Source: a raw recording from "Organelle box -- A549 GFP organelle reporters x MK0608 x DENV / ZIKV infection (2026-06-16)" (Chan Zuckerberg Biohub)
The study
Live A549 human lung adenocarcinoma cells carrying a GFP organelle marker and an mCherry virus reporter are imaged with or without dengue or Zika virus, in the antiviral MK-0608 (blocks viral genome replication) or its solvent DMSO. With this marker, uninfected and dengue-infected wells were filmed, each with drug or DMSO.

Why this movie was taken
It is one of 9 fields from well B2, uninfected with 30 µM MK-0608, a drug control without virus. Top left: GFP-TOMM20 (mitochondrial outer membrane). Top right: label-free phase, one plane. Bottom left: mCherry pAL40, a dengue infection sensor; from general knowledge, not the record, such sensors are anchored in the endoplasmic reticulum and move into the nucleus when cut by viral protease. Bottom right: merge, GFP green, mCherry magenta. Spinning-disk confocal, 0.353 µm per pixel; 4 frames at 0, 6, 12 and 18 h after the first frame. GFP is a maximum projection that may not span the whole cell depth; gamma 0.7, fixed contrast, brightest parts can saturate; no bleaching, drift or focus correction. Cells can move, divide or detach unseen between frames. Nobody chose the field for what it shows; it may be uneventful.

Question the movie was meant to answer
In uninfected cells given MK-0608, do mitochondrial shape and distribution, sensor signal and location, and cell number or appearance change over 18 h, or stay the same?

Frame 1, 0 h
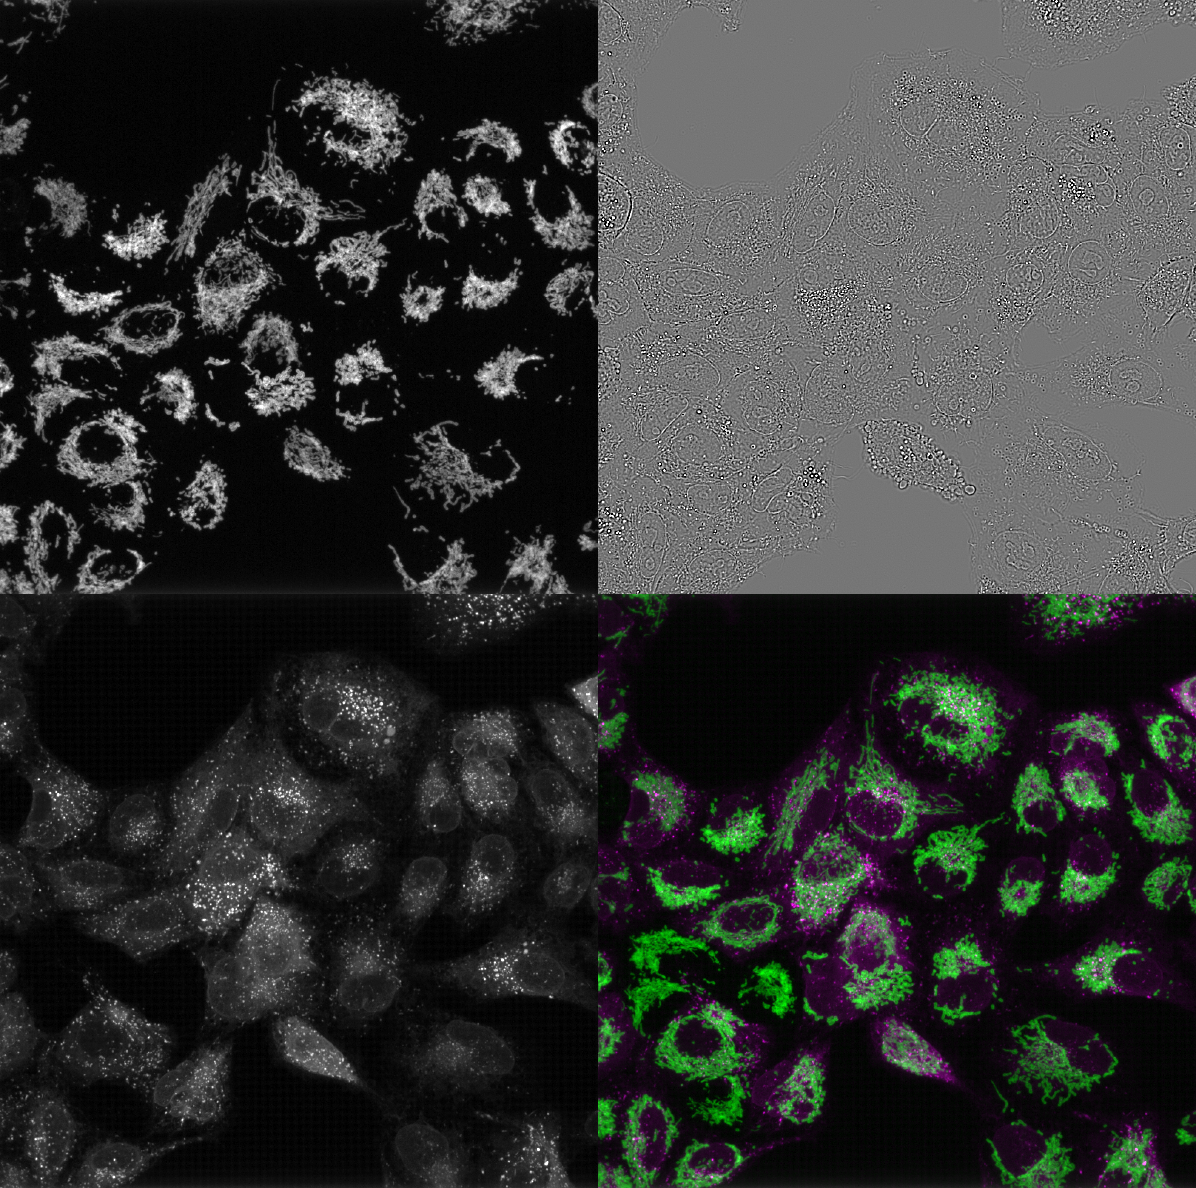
These A549 lung epithelial cells are uninfected, so the film tests whether MK-0608 alone disturbs its host. The drug is a nucleoside analogue aimed at the viral RNA polymerase. The related 2′-C-methyl-ATP is a poor substrate of the mitochondrial RNA polymerase in vitro but blocks further extension once incorporated (PMC3499576), which makes mitochondria a sensible place to look for toxicity. Mitochondria normally fuse, divide and travel along microtubules, so network shape reports that balance, though TOMM20 does not measure respiration.

At this first time point the networks look intact. Most cells gather mitochondria around the nucleus as rings or one-sided crescents, mixing short rods with tubules, while a few well-spread cells extend long, parallel tubules toward their edges, probably along microtubules. Widespread fragmentation or swelling is not evident. The cells form a flat, incomplete sheet, with nearly a fifth of the field open to move into; one compact, spindle-shaped cell is strongly granular in phase and may be thicker or stressed. A cell cut by the left edge is rounded with a sharp phase border, as before division or detachment; it expresses almost no TOMM20 or sensor, so its mitochondria cannot be judged.

Sensor level varies, and a few cells with clear mitochondria have almost none. It is mostly diffuse, with juxtanuclear puncta that could be lysosomes holding acid-resistant mCherry. Most nuclei are dimmer than their surroundings and a few match or exceed them; without virus, this is the sensor's background, not evidence of viral cleavage.

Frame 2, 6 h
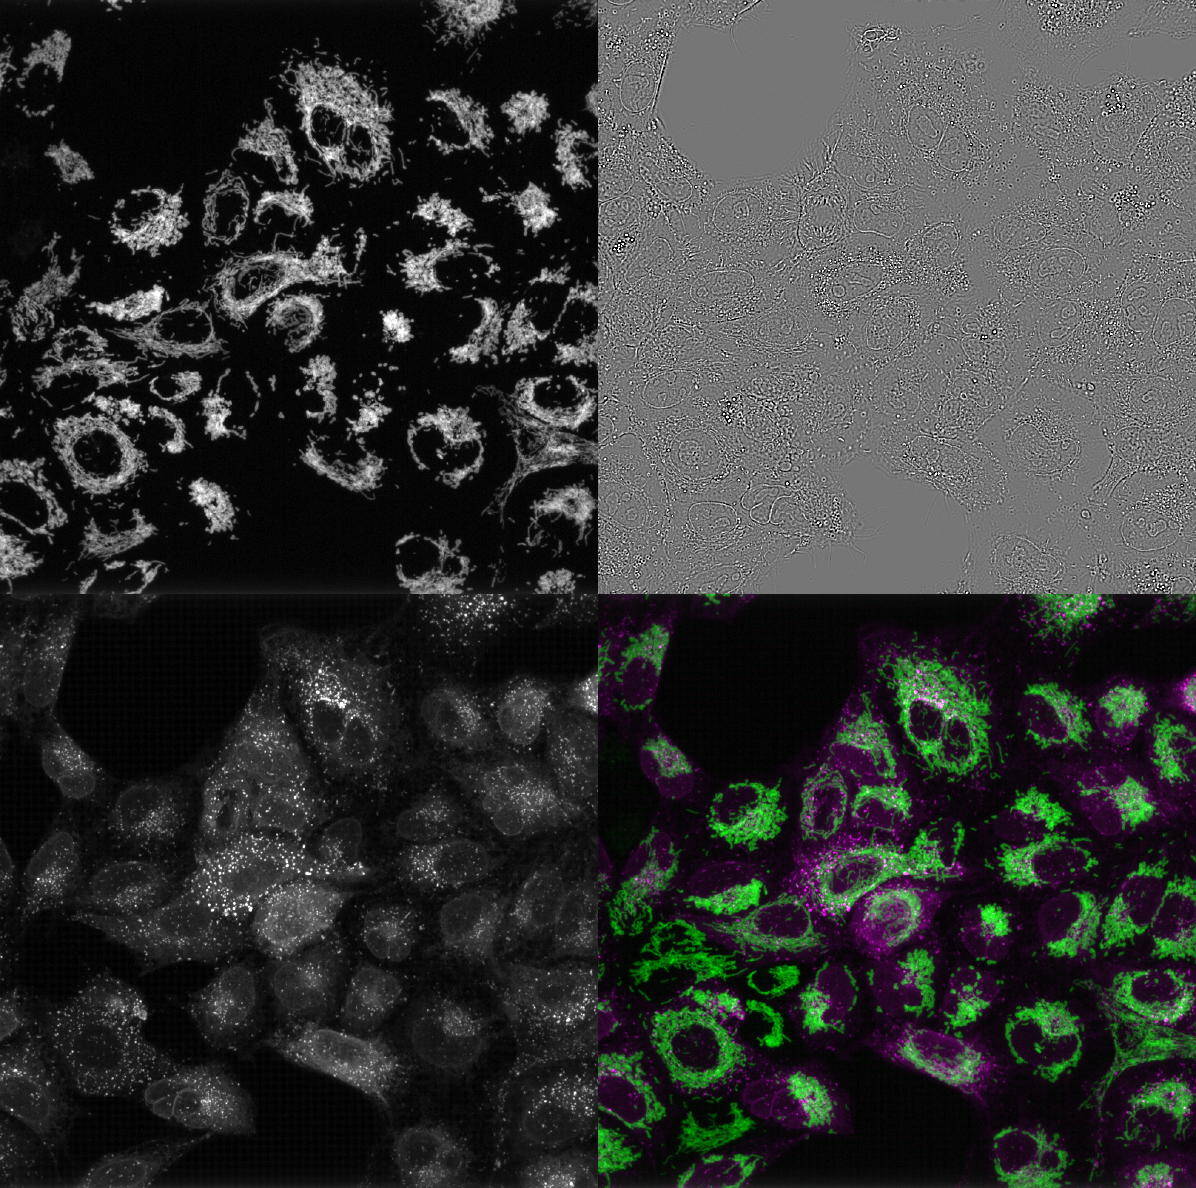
The cells go on dividing and moving under MK-0608. At the margin of the upper gap, one cell is almost certainly in mitosis: its border bristles with retraction fibres, no nuclear outline remains, and the sensor is excluded from an elongated central zone, probably the chromosomes and spindle. Its mitochondria are pushed outward into a ring yet remain long tubules, so fission need not be extensive at this stage. At the left edge, two neighbouring cells lie where the rounded, marker-poor cell was at 0 h. Both are almost free of sensor and TOMM20, so they are probably its daughters.

Elsewhere mitochondria are reshaped mainly as cells move and spread. The compact, granular spindle cell has probably flattened: a broader, smoother cell with similarly strong sensor signal lies in its place, its mitochondria in a crescent beside the nucleus. This weakens my earlier suggestion of stress. A stretched cell near the right edge has long tubules running into its arms, whereas several small cells below the centre hold tight clusters with short or beaded outlying pieces. Those could reflect less spreading, recent division or local fission. There is no field-wide fragmentation or swelling, and open space has fallen from about 18% to 11% of the field.

Sensor puncta persist beside nuclei, with no general shift into nuclei. I see no clear cell loss, though exchange across the edges makes counts unreliable, and this well alone cannot assign any change to the drug.

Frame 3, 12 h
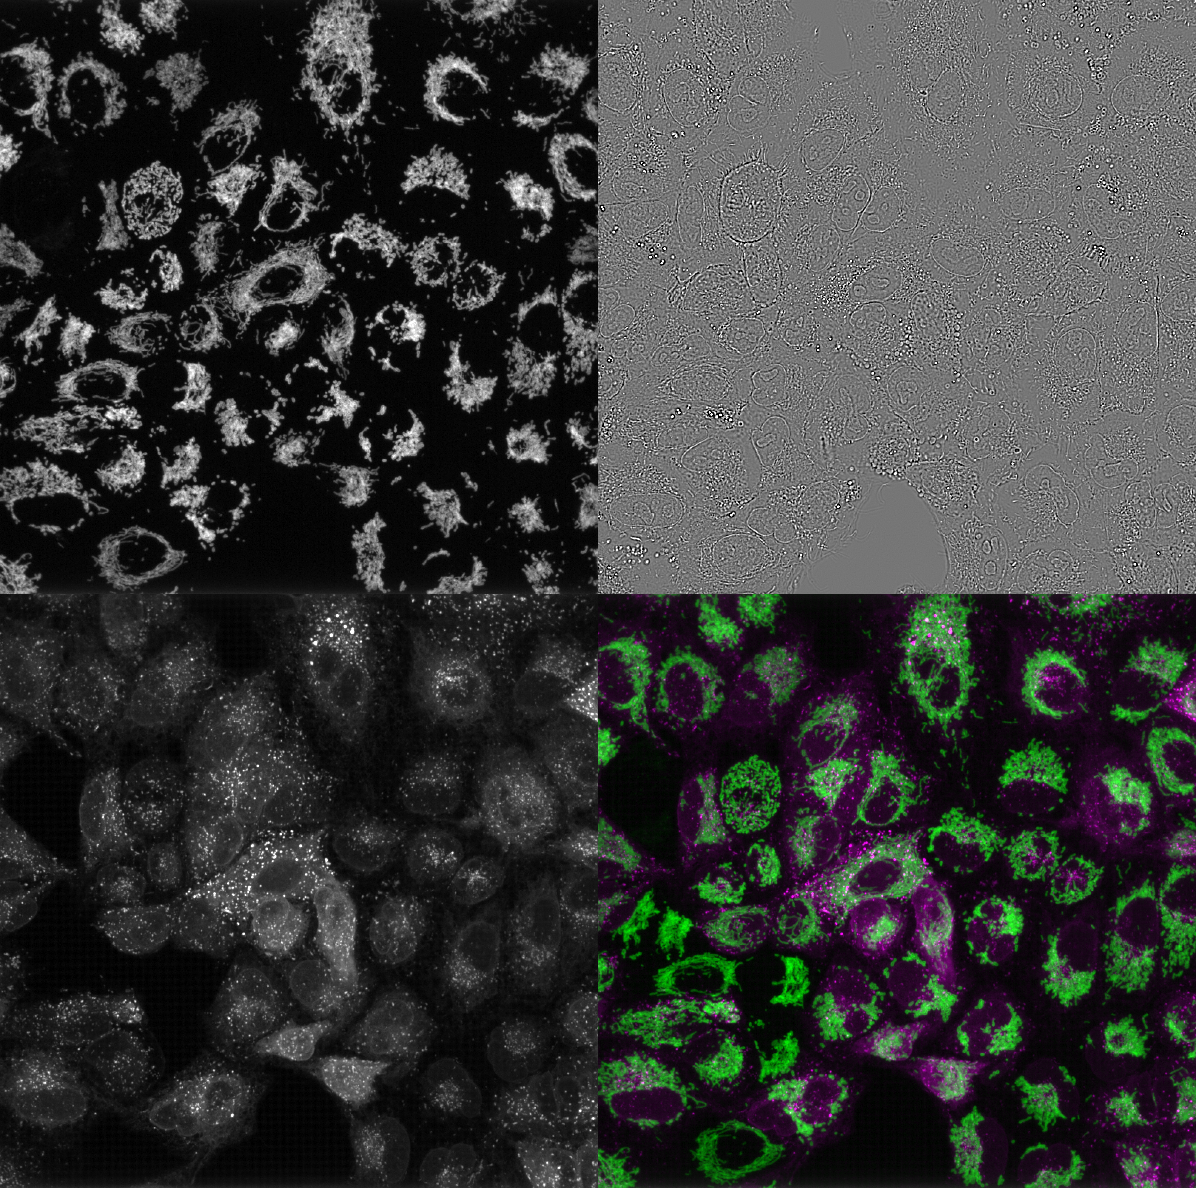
The sheet is filling in under MK-0608, through division and migration. Cells now occupy most of the upper gap and the lower gap has shrunk, leaving only about 2–3% of the field open, although cells may also have entered from outside.

One cell near the former upper gap has rounded up, with a sharp, spiky border in phase and no nuclear outline. Its short mitochondria are spread through the cell, around and into a central zone poor in sensor. This fits mitosis, when CDK1 is known to phosphorylate and activate the fission protein DRP1 so that mitochondria can be shared between daughters (PMC7998912). The mitotic cell at 6 h had kept longer tubules, so the extent of fission differs between cells or stages of mitosis. Short pieces fill this cell throughout; other small cells show some, but most interphase neighbours keep tubular rings and crescents, which does not suggest a general toxic fragmentation.

The mitotic cell of 6 h is gone, and two close nuclei now lie near its place, possibly its daughters. Two small, similar cells right of centre are probably sisters. Two strong-sensor cells lie close together where one lay beside the lower gap, and another such pair has replaced the single strong-sensor cell just below the central bright-puncta cell. These are probable divisions, though no cleavage furrow was caught.

Sensor puncta persist, notably in the central bright-puncta cell, without a field-wide nuclear shift.

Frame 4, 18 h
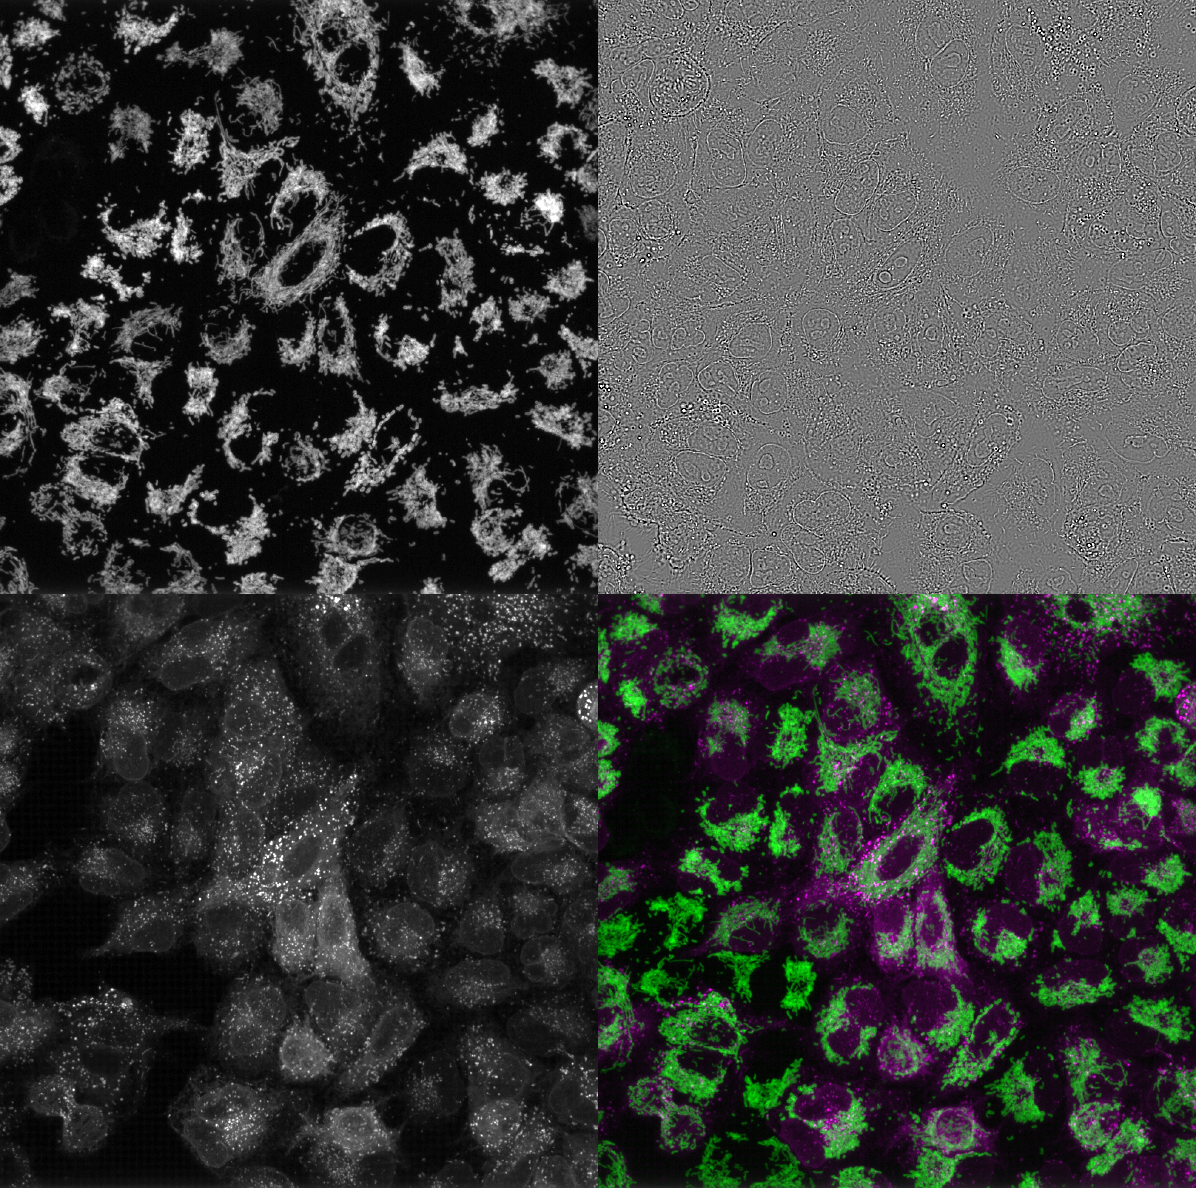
The cells go on proliferating and packing together under MK-0608. The rounded cell from 12 h is gone, and in its area flattened cells carry compact, one-sided mitochondrial clusters. Some are probably its daughters, rebuilding interphase networks as CDK1 activity falls, but the division went unseen and I cannot match them securely. Near the upper left edge, a cell that probably had a mitochondrial ring is now round with a sharp phase border, dispersed short mitochondria and a sensor-poor centre, consistent with a new mitosis. A strong-sensor cell cut by the right edge is also round. Both gaps have essentially closed.

One cell below centre carries its mitochondria partly as beaded strands along the nucleus. Similar beads lay in small cells below the centre at 6 h, so this is more likely part of the normal range than a late drug effect. The central bright-puncta cell keeps long, parallel tubules, and puncta persist without a general nuclear shift.

Over 18 h, then, the cells became more crowded, while mitochondria stayed varied without general collapse. The sensor around mitochondria kept nearly the same brightness and most nuclei stayed dimmer than their surroundings, so there was no cleavage pattern. Subtler effects on respiration or growth rate would need functional assays and a matched comparison with DMSO wells.

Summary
These uninfected A549 cells kept dividing, moving and packing together in MK-0608 while their mitochondria continued to reorganise. Mitochondria fuse, divide and move along microtubules, so their layout follows each cell's spreading and cell cycle. At 0 h, an incomplete sheet held mostly perinuclear rings and crescents, with long tubules in a few spread cells and one rounded, marker-poor cell at the left edge. By 6 h, two marker-poor cells lay in that cell's place, a compact, granular cell had probably flattened, and a cell beside the upper gap was in mitosis with mitochondria still tubular. By 12 h, cells had filled most of the upper gap; another cell had rounded in mitosis, with short, dispersed mitochondria, while most interphase neighbours kept their networks. By 18 h, that cell was gone, another had probably entered mitosis, and the gaps had essentially closed. Each cell's network probably covered somewhat less area, as crowding left less room to spread. The sensor stayed diffuse with juxtanuclear puncta, which may be lysosomal, and never shifted generally into nuclei.

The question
The movie answers the question partly. Mitochondrial shape and distribution changed in individual cells at every interval, but no general fragmentation, swelling or collapse appeared; beaded mitochondria occurred in a few cells from 6 h. Sensor brightness around mitochondria was nearly constant, so its rise across the field (about 1.5-fold) mainly reflects more cells. Its location did not change: the median nucleus held about 0.8 of the signal around it at 0 and 18 h. In a dengue-infected DMSO field, by contrast, the sensor had plainly moved into most nuclei by 12 h. Open space fell from about 18% to none detected, and the count of cells, made by eye, rose from roughly 45 to over 80, through probable division, immigration or both; widespread rounding or loss was absent. Two uninfected DMSO fields show the same range of mitochondrial shapes, including beads, with rounded, mitosis-like cells and gap filling, so no gross drug effect stands out. A few fields with different starting densities and four frames cannot exclude subtler effects on growth, respiration or mitochondria.

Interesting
1. Marker level may be inherited. The rounded edge cell almost lacking both TOMM20 and sensor at 0 h gives way to two such cells at 6 and 12 h. A strong-sensor cell near the centre at 0 and 6 h is replaced by a strong-sensor pair at 12 and 18 h, and a patch of sensor-poor cells with bright mitochondria persists at the left throughout. Because the sensor can be missing while TOMM20 stays bright, the two transgenes may be lost or silenced separately. The patterns are clear, but ancestry is only probable. Frequent imaging with lineage tracking, then sorting and regrowing the classes, would test it.

2. Mitochondrial fission may vary between mitoses. The dividing cell at 6 h kept a ring of long tubules, whereas the one at 12 h held mostly short pieces. Different mitotic stage or cell thickness could explain this. Imaging every few minutes with a DNA label would decide, alongside dividing cells in DMSO, where one rounded cell also kept tubules.

3. A large upper cell appears to have two nuclei in all four frames, within one mitochondrial network, and remains undivided. It may be polyploid after failed cytokinesis. I am moderately sure; a lobed nucleus or overlap is possible. DNA and membrane labels would decide, and counts in DMSO wells would test any drug link.

4. The central bright-puncta cell keeps tubular mitochondria, so heavy sensor accumulation need not disrupt them. Its identity across frames is fairly secure, but the lysosomal origin is a guess. LAMP1 labelling, plus a membrane-potential dye, would test both.

